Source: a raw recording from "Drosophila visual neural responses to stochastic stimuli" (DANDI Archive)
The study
The authors alter ion channel expression in single neuron types of the fly's motion-detection circuit and ask how the timing of these inputs affects the speed tuning of motion detection. Tm3 neurons are excitatory medulla inputs to the direction-selective T4 cells.

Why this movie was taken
It is one of many recordings of neural responses to visual stimuli. This is a living female control fly (Tm3_ArcLD, no manipulation listed); other flies in the set carry RNAi against the calcium channel cacophony in Tm3. One panel shows two-photon fluorescence (930 nm) from Tm3 in the optic lobe, labelled with the voltage indicator ArcLight, which dims slightly on depolarisation; signals may be too small to see. The clip is an excerpt, raw frames 1891-2670 of 10060, four averaged per frame: 195 frames, about 0.31 s apart, 0 to 59.69 s, assuming 13 Hz (the series header says 3 Hz, taken to be an error). Frames appear already motion-corrected, which can leave black margins and jumps; 1 px smoothing, fixed contrast, no bleaching correction. Horizontal stripes or uniform flicker are probably stray stimulus light. Scale, stimulus identity and stimulus times are not given; the view may be rotated or mirrored. The clip was not chosen for its content.

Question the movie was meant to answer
How does the membrane voltage of unmanipulated Tm3 neurons change over time during visual stimulation, if at all?

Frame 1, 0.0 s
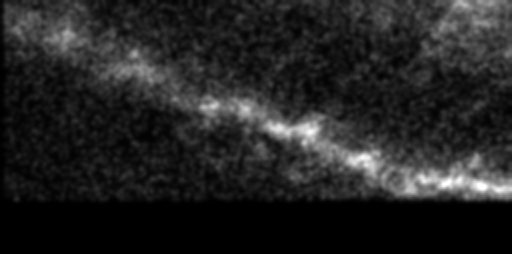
Tm3 neurons carry brightness-increment (ON) signals through the medulla of the fly's optic lobe. From other work, light hyperpolarises L1 lamina cells, which release inhibitory glutamate; together with GABAergic circuits, this sign inversion lets Tm3 depolarise when its patch of the visual field brightens [PMC6845231]. Each Tm3 collects L1 input from several neighbouring columns, so adjacent cells sample overlapping patches, and Tm3 output arbors in the deepest medulla layer excite T4 dendrites before the axon runs on to the lobula [PMC4496578]. T4 compares inputs with different timing, so the speed of Tm3's voltage response could help set which motion speeds T4 prefers. Voltage-gated calcium channels such as cacophony may shape that timing; this control fly shows Tm3 with no manipulation listed.

ArcLight sits in the membrane, and here it fills a continuous, beaded band, probably one medulla layer where the arbors of many Tm3 cells line up side by side. The brighter knots are probably dense arbors of single columns, or a few overlapping ones. Short processes branch off the band, and the diffuse patch beyond the dark neuropil may be another Tm3 layer or neuropil, though I can't identify it.

Brightness along the band reflects membrane density, expression and focus as well as voltage, so this frame sets only a reference. Depolarisation would appear as slight dimming of the same arbors, and hyperpolarisation as brightening.

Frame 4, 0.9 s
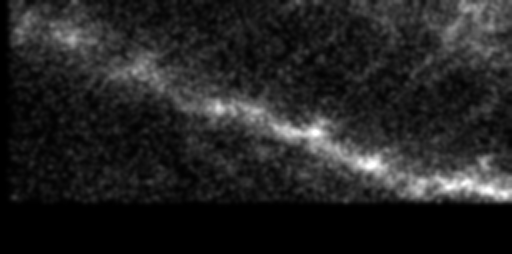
Tm3 shows no voltage change that I can separate from noise over this first second. The arbors along the band keep the same order and roughly the same relative brightness, and the knots' small fluctuations reverse from one frame to the next without any shared dimming. The tissue slides a little way along the band. This doesn't show that the cells are silent: in other work Tm3 responds to brightening with brief depolarisations, and averaging over about 0.3 s would dilute them. Neighbouring columns viewing different stimulus contrasts could also respond out of step.

Faint, roughly parallel processes cross the dark neuropil, running obliquely between the band and the diffuse patch. They are probably Tm3 neurites running along the columns, which strengthens the idea that the patch is another Tm3 layer. Each seems to come and go in single frames, but the clearest, near the bright end of the band, stands out when this first second is averaged. So few photons come from such thin fibres that their flicker needs neither voltage nor a change of focus.

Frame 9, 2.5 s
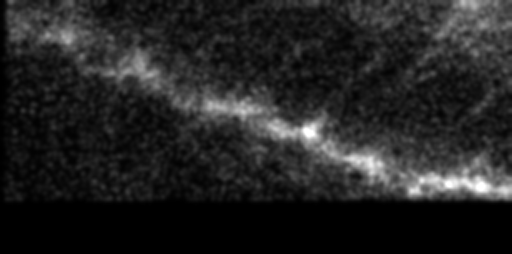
Tm3 again shows no voltage response I can separate from noise and tissue movement. The second of the two mid-band knots, nearer the band's bright end, loses its compact core at 1.5 s, when the core is about 12% dimmer, and regains it by 1.8 to 2.2 s. The tissue makes its largest sideways excursion at that moment, so smearing within the averaged frame is a likelier cause than depolarisation of that column. At 2.5 s the same knot looks streaked, but its brightness is unchanged within noise. The oblique neurites recur on the same paths throughout, as fixed fibres should.

With a single frame scattering by roughly 2 to 3% for a whole arbor and 4% for a knot's core, a response of a few percent in one column could be hidden here. Finding one would probably require averaging each column's arbor over many stimulus presentations. Over these seconds the band as a whole holds steady, which argues against a large voltage shift shared by all the cells.

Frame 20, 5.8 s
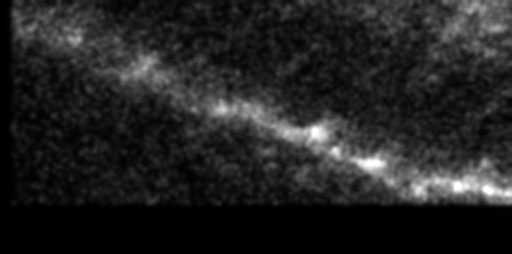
Tm3 still gives no voltage signal that I can separate from noise and movement. Through 5.8 s the same arbors persist along the band, and the band's overall brightness changes by no more than about 2%. The second knot looks compact at 4.6 s, spread at 5.2 s and bar-like at 5.8 s, and a small bead stands out between the two knots at 5.8 s. The total signal of each knot stays within a few percent all the while, so neither hyperpolarisation nor depolarisation of that column is indicated; photon noise alone reshapes arbors this much from frame to frame.

Several oblique neurites run in parallel throughout this interval, whichever of them happens to be clear in a given frame. The whole tissue sits displaced along the band at 5.8 s, and the fly's own muscle activity may be moving the brain. If the stimulus here was stochastic, correlating each arbor's full-rate trace with local contrast could recover small responses that the eye cannot.

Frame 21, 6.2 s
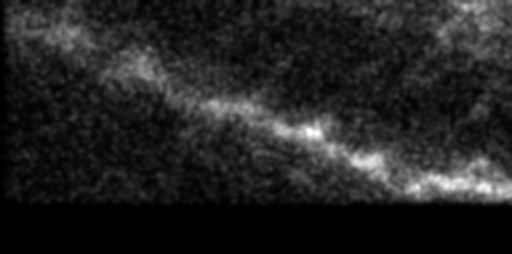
Tm3 shows no identifiable voltage response in this step, although its brightest arbors at the far end of the band look different. Two compact peaks there soften while the membrane between them brightens, but the total signal of those arbors changes by only about 2%, within noise. A redistribution without a net change gives no sign of depolarisation, which should dim an arbor as a whole. The small bead between the two mid-band knots, seen in a single frame, blends into the band as the tissue slides back along it.

Sideways movement between these frames and photon noise are enough to explain the change in outline. The short process rising from the band near this end has stood at the same place since the start, so it is a stable part of the arbor whether or not its connection happens to show. Local voltage differences between columns remain possible, but a dimmer peak alone can't reveal them; total signal over each whole arbor is the safer measure.

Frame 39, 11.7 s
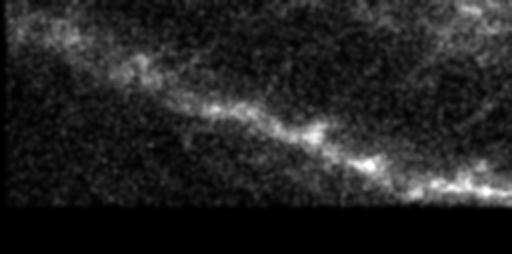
Tm3 shows no response-like voltage change through 11.7 s, though the band has become about 2 to 3% dimmer than at the start. That slow loss could be bleaching, slow focal drift or a slight depolarisation; brightness alone can't tell them apart. In other work Tm3's response to a brightness step is mostly transient, with a maintained part only 10 to 20% of the peak [PMC5737883], so even cells following the stimulus would add little steady change. Without stimulus times, this stretch can't separate brief responses from none.

The far-end arbors seem to exchange peaks between 8.0, 8.9 and 11.7 s, and the short process there looks by turns like a loop, a tuft and a stalk. Averaged over the interval these parts keep one arrangement, with the process as a short stalk tipped by a knob, so the changes are mostly photon noise on a fixed, branched arbor. A neurite crossing the neuropil nearby is present throughout on the same path, which supports a fixed fibre.

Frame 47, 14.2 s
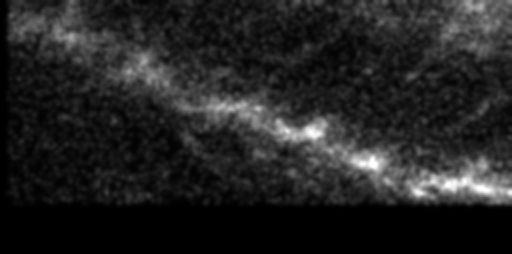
Tm3 again shows no voltage change that stands out from noise: the two mid-band knots stay in place from 11.7 to 14.2 s, and their brightness flickers without a shared trend. Any voltage signal is either smaller than this scatter or too brief to survive averaging.

At the far end, the Tm3 membrane encloses a small dark gap, easy to see from 13.2 to 14.2 s but present since the start. The gap is probably occupied by unlabelled partner neurons or glia between Tm3 branches, since neuropil packs many cell types together. Its constant place is what fixed anatomy predicts.

Faint strands also lie on the side of the band away from the diffuse patch, catching the eye at 14.2 s. At least two thin, curved processes hold their place there when the frames so far are averaged, so they are real labelled membrane rather than noise. They may be neurites continuing past this layer: in other work Tm3 axons leave the medulla for the lobula [PMC4496578], though I can't follow these to a target.

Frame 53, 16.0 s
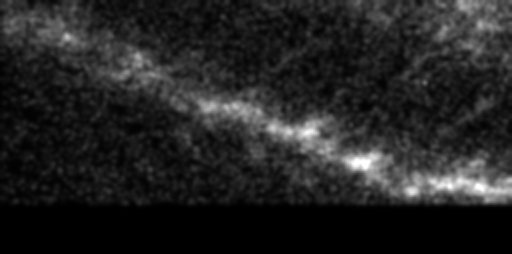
Tm3 again shows no voltage response that I can separate from noise. The second mid-band knot, nearer the bright end, is about 8% dimmer at its core at 15.1 s, recovers at 15.4 s, dips slightly at 15.7 s and is about 9% brighter than usual at 16.0 s. ArcLight is fast enough in other work to follow changes at this pace [PMC3842285], so speed alone doesn't rule out voltage. Each excursion is only about twice the core's normal scatter and lasts one frame, however, and such swings are expected by chance over a recording this long.

Neurites crossing the neuropil toward the diffuse patch keep their paths, with several in parallel at 15.1 and 16.0 s, supporting fixed fibres that run between the layers. The processes on the band's other side are hard to see in single frames, but averaging this interval still shows them in place. The dark gap at the far end also persists. What looks like disappearance in one frame therefore says little about the cells or their anatomy.

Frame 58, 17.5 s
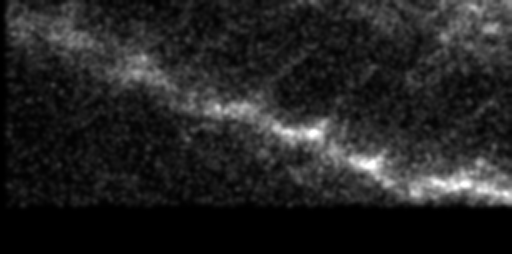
Tm3 shows no voltage change in this interval that I can separate from noise. The first mid-band knot, farther from the band's bright end, looks compact at 16.6 s, spread at 16.9 s, compact again at 17.2 s and streaked at 17.5 s, while its neighbour briefly splits into two lobes at 16.9 s. Neither arbor's total signal moves beyond its usual scatter, so these outlines carry no evidence of depolarisation. The tissue drifts slightly along the band at the end of the interval.

A short spur leaves the first knot toward the diffuse patch. It has been there since the start, and over this interval a neurite can be followed nearly in line with it, slanting across much of the dark neuropil. The spur is therefore probably the base of that Tm3 neurite, which supports reading the knots as arbors of individual columns, or a few of them. The join is still short of proven, because the fibre fades before it clearly enters the patch.

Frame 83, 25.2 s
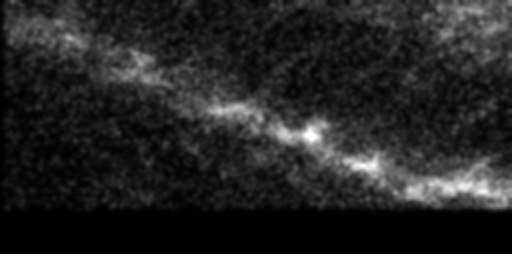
Tm3 gives no brief response that I can separate from noise through 25.2 s, but the band keeps losing signal slowly and is now about 5% dimmer than at the start. The fall is gradual and spans several arbors, as bleaching or slow focal drift would produce. A slow shared depolarisation would dim ArcLight in the same direction, so I can't exclude a small one. At 21.5 s the first knot looks forked and the second softer, yet the first keeps its core brightness and the second dips only about 5%, close to its usual scatter. That is not a shared depolarisation.

The spur on the first knot is present throughout and is probably a fixed branch of that arbor. Averaging the whole stretch from 17.5 to 25.2 s brings out several evenly spaced, parallel neurites leaving the band, including one in line with the spur. Their stability shows that the tissue stays near one plane from second to second, which would help stimulus averaging. Small or brief responses in individual columns remain possible beneath this scatter.

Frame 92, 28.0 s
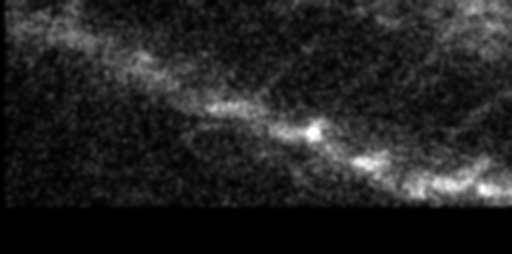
Tm3 shows no voltage change through 28.0 s that I can separate from noise. The first mid-band knot's core is about 8% dimmer at 25.8 s and 9% brighter at 28.0 s, each about twice its normal scatter and each within a single frame; its neighbour does not follow. Neighbouring columns can depolarise at different times, but isolated excursions of this size are expected by chance.

The Tm3 neurites do not change over these seconds. One near the far-end arbors shows only a short piece at 26.5 s and a longer stretch at 27.7 and 28.0 s, and a second rises from the arbor next to the first knot, on the side away from the far end. Both have followed the same paths since the start, and how much of each shows in a frame is set mainly by the few photons a thin fibre gives. Their shared slant and regular spacing support column-parallel neurites linking the band toward the patch.

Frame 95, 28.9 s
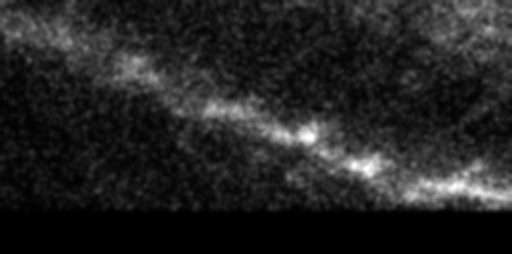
Tm3 shows no voltage change here that I can separate from noise. The first mid-band knot looks broader at 28.6 s, but its core brightness stays within about 3% of usual from 28.3 to 28.9 s, and the far-end arbors merge into a more continuous streak without any change in their total signal. With no net dimming in either arbor, nothing here suggests depolarisation.

The two mid-band arbors look alike: each extends a short lobe toward the diffuse patch, with a similar slant. The first knot's lobe has been present since the start, while the second's was weak then and is now easy to see. A repeated shape is expected if neighbouring columns hold copies of the same cell type, so it modestly supports reading the knots as columnar units. A thin strand joins the second knot to the far-end arbors. It is probably fine Tm3 membrane spreading within the layer, where neighbouring arbors overlap, but I can't tell which cell it belongs to.

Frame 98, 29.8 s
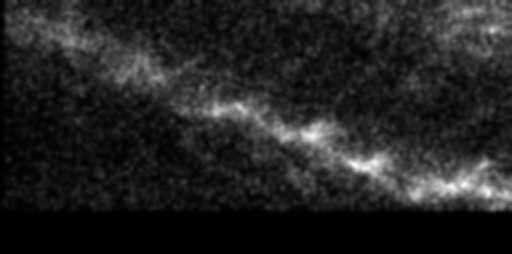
Tm3 shows no voltage change here that I can separate from movement and noise. The first mid-band knot is slightly brighter at its core at 29.2 s and slightly dimmer at 29.8 s, a swing within its usual scatter, and the tissue slides along the band between those frames. The arbor's total signal hardly changes, so depolarisation is not indicated.

At 29.2 s the second knot looks like a branched arbor with three short arms, and the dark gap among the far-end arbors is easy to see. The gap has kept its place since the start, so it reflects fixed anatomy. The individual arms could be partly photon noise, apart from the lobe toward the patch, which recurs. The strand from the second knot toward the far end is visible again and is probably real Tm3 membrane. By 29.8 s a faint process slants from a dimmer arbor near the band's other end; averaging earlier frames shows a fibre on that path too, so it is probably another neurite rather than a chance streak.

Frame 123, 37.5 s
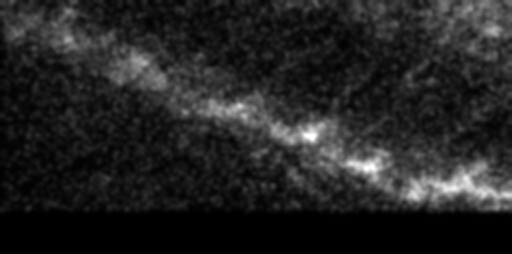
Tm3 shows no abrupt voltage change through 37.5 s, but the slow loss of signal continues and the band is now about 7% dimmer than at the start. Bleaching or slow focal drift is likelier than a steadily growing depolarisation, though ArcLight brightness alone can't decide. The arbors keep their order. The first mid-band knot looks compact or streaked from frame to frame and its neighbour bar-like or forked, with no change in total signal beyond the scatter that few photons produce.

The neurite near the far-end arbors is present throughout, including at 33.8 s when it is hard to see, as expected of a fixed fibre. Averaged over this interval, another lines up with the first knot's lobe and runs across much of the dark neuropil toward the patch, which supports the lobe as that neurite's base. The strand beside the second knot also persists. The process from the dimmer arbor near the band's other end, suspected at 29.8 s, is confirmed by averaging, so neurites leave the band at several regularly spaced arbors.

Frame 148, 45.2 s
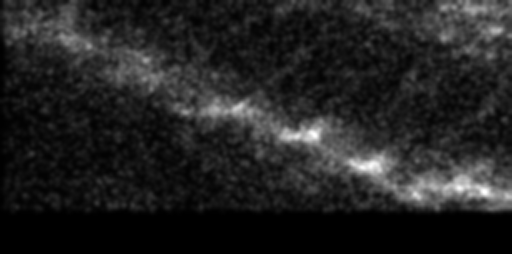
Tm3 shows no abrupt or response-like voltage change through 45.2 s; the arbors keep their order while the band's slow dimming reaches about 8%. The outlines seen in single frames (a compact core in the first knot at 40.0 s, a fork or two lobes in the second at 41.2 and 42.8 s) are mostly photon noise. Beneath them a slower change is real: averaged over seconds, the second knot has turned from a bar toward a crescent since the start, and the far-end arbors have spread. A gradual drift in which part of each branched arbor is in focus would do this; voltage would not redraw an arbor.

A thin neurite slants toward the diffuse patch from the arbor next to the first knot, on the side away from the far end, throughout this interval. It follows the path of the second neurite I noted at 28.0 s, so it is a fixed fibre. With parallel fibres at the neighbouring arbors, it strengthens the case for one or more neurites per column, though where they end in or near the patch remains unclear.

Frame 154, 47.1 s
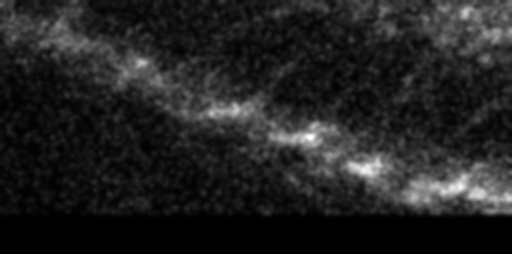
Tm3's arbors dim together at 47.1 s, by about 5%, for one 0.3 s frame: the largest shared dip so far. A brief depolarisation of all columns could look like this, but the dark neuropil between and beside the labelled layers dims by about 12% in the same frame. Loss of light across the whole field, from the laser or stray stimulus light, is therefore likelier than voltage. The dip matters because it shows that a shared change of this size would be noticed. The second mid-band arbor also looked a little dimmer at its core at 46.8 s, but so did the first knot, and neither arbor's total signal left its usual scatter, so this is not a response confined to one column.

The neurite slanting from the arbor beside the first knot and another near the far end keep their earlier paths, as fixed fibres should. Faint processes on the band's side away from the patch also keep their places, so the possibility that Tm3 axons continue that way stands.

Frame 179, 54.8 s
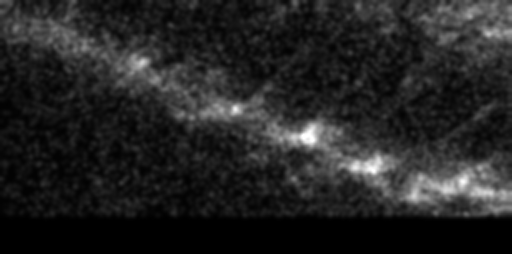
Tm3 gives no clear voltage change through 54.8 s, while the slow dimming of the band reaches about 9%. The first mid-band knot brightens at 54.8 s, by about 11% at its core and 7% over the whole arbor. Hyperpolarisation would brighten ArcLight, and the knot's neighbours do not brighten with it. Seen in one frame, though, the change is only about two and a half times the arbor's scatter, so noise or a small shift in focus could equally explain it. The second knot is unremarkable, so its slight dimming at 46.8 s gains no support as a response.

The neurites from the arbor beside the first knot and near the far end are both straight and nearly parallel at 54.8 s, on their earlier paths and somewhat easier to see than usual. Averaging this interval adds a third between them, in line with the first knot's lobe, and shows each crossing much of the dark neuropil. This strengthens the reading of fixed, column-parallel Tm3 fibres, although their endings at the patch remain unresolved.

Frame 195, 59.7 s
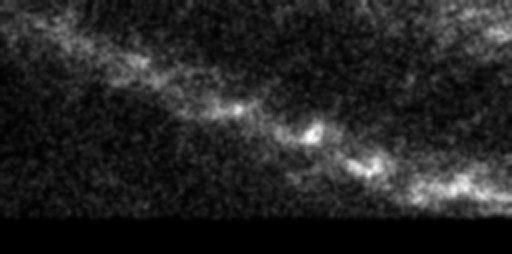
Tm3 ends the clip with one weak local candidate for a voltage change. The first mid-band knot stays about 7% brighter from 54.8 to 55.4 s, then returns to its usual level at 55.7 s, while its neighbours do not change together with it. Hyperpolarisation confined to one column would look like this. But it is only the strongest of many local fluctuations, barely beyond what chance gives over a minute, and its core brightened more than its lobe, so a shift in focus remains possible. The later changes between bar and compact core are within noise. The second knot's V-shaped outline persists across this interval, as slow focal drift would produce.

A thin neurite in line with the first knot's lobe runs toward the diffuse patch throughout. Averaged over the minute, it and its parallel neighbours can be followed to near the patch, which supports the lobe as a neurite's base. Curved processes on the band's other side also persist, so Tm3 membrane probably lies there, possibly axon.

Across the minute the band dims slowly by about 10%, with no abrupt, lasting, shared voltage shift. Small or brief responses remain untested without stimulus times and full-rate traces.

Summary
In other work, light hyperpolarises L1, and the resulting sign inversion, through glutamate and also GABAergic circuits, lets Tm3 depolarise when its patch of the visual field brightens [PMC6845231]. Tm3 output then excites T4, which compares inputs with different timing to detect motion direction. Here, ArcLight in the Tm3 membrane outlines a beaded band, probably one medulla layer with columnar arbors side by side. Another labelled region, possibly a second Tm3 layer, lies beyond darker neuropil.

From 0 to 59.7 s the arbors kept their order while the band dimmed slowly, by about 10%. Bleaching is the likeliest cause, helped by focal drift because arbors faded unequally; another control fly lost a similar fraction. The quick changes of the mid-band arbors between compact, streaked and forked outlines (for example at 2.5 and 21.5 s) are mostly photon noise on steady arbors, with sideways tissue movement added (1.5 and 5.8 s). Slower changes were real: the second mid-band arbor turned from a bar to a crescent, and the far-end arbors broadened by about a third, probably through slow drift in focus. Slanting neurites stayed on the same paths throughout, as fixed fibres should.

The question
The movie answers the question only partly. Unmanipulated Tm3 showed no abrupt or response-like voltage change shared across the band. The gradual 10% dimming can't by itself exclude a small, slow depolarisation. The one shared dip, about 5% at 47.1 s, lasted a single frame and also dimmed the unlabelled neuropil, so it was probably a loss of light rather than voltage. The nearest local candidate is a 7% brightening of the first mid-band arbor from 54.8 to 55.4 s, the direction expected of hyperpolarisation, but it is barely beyond chance and could be focus. A shared change of about 5% in a 0.3 s frame would have been noticed; one arbor would have needed roughly 9%, or about 5% held for a second. Smaller, briefer or out-of-step responses could be hidden. This is not evidence that Tm3 is silent; stimulus-aligned, full-rate traces are needed.

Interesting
1. Parallel neurites leave the band at several regularly spaced arbors and, averaged over the minute, can be followed to near the other labelled region. One lines up with the first mid-band arbor's lobe, and in another control fly similar fibres bridge two labelled layers. This could be one or more Tm3 neurites per column, giving a map of visual space. I'm fairly confident of the fibres, moderately of the column reading. Sparse labelling with a volume stack, plus local receptive-field mapping, would test it.

2. At least two thin, curved processes persist on the band's other side throughout the clip. They are real labelled membrane and could be Tm3 axons continuing toward the lobula, where Tm3 is known to project [PMC4496578], but off-target expression is possible. Confidence in the axon reading is low to moderate. Tracing single labelled cells to the lobula would test it.

3. Arbors at the far end and mid-band stay brighter than those at the opposite end (0.0 to 59.7 s). The difference is fairly certain, but its cause isn't: the plane may cut the curved layer obliquely, or expression or arbor density may vary. Imaging at several depths with a second, voltage-insensitive membrane marker would help separate these, and would show how much of the slow dimming is voltage.

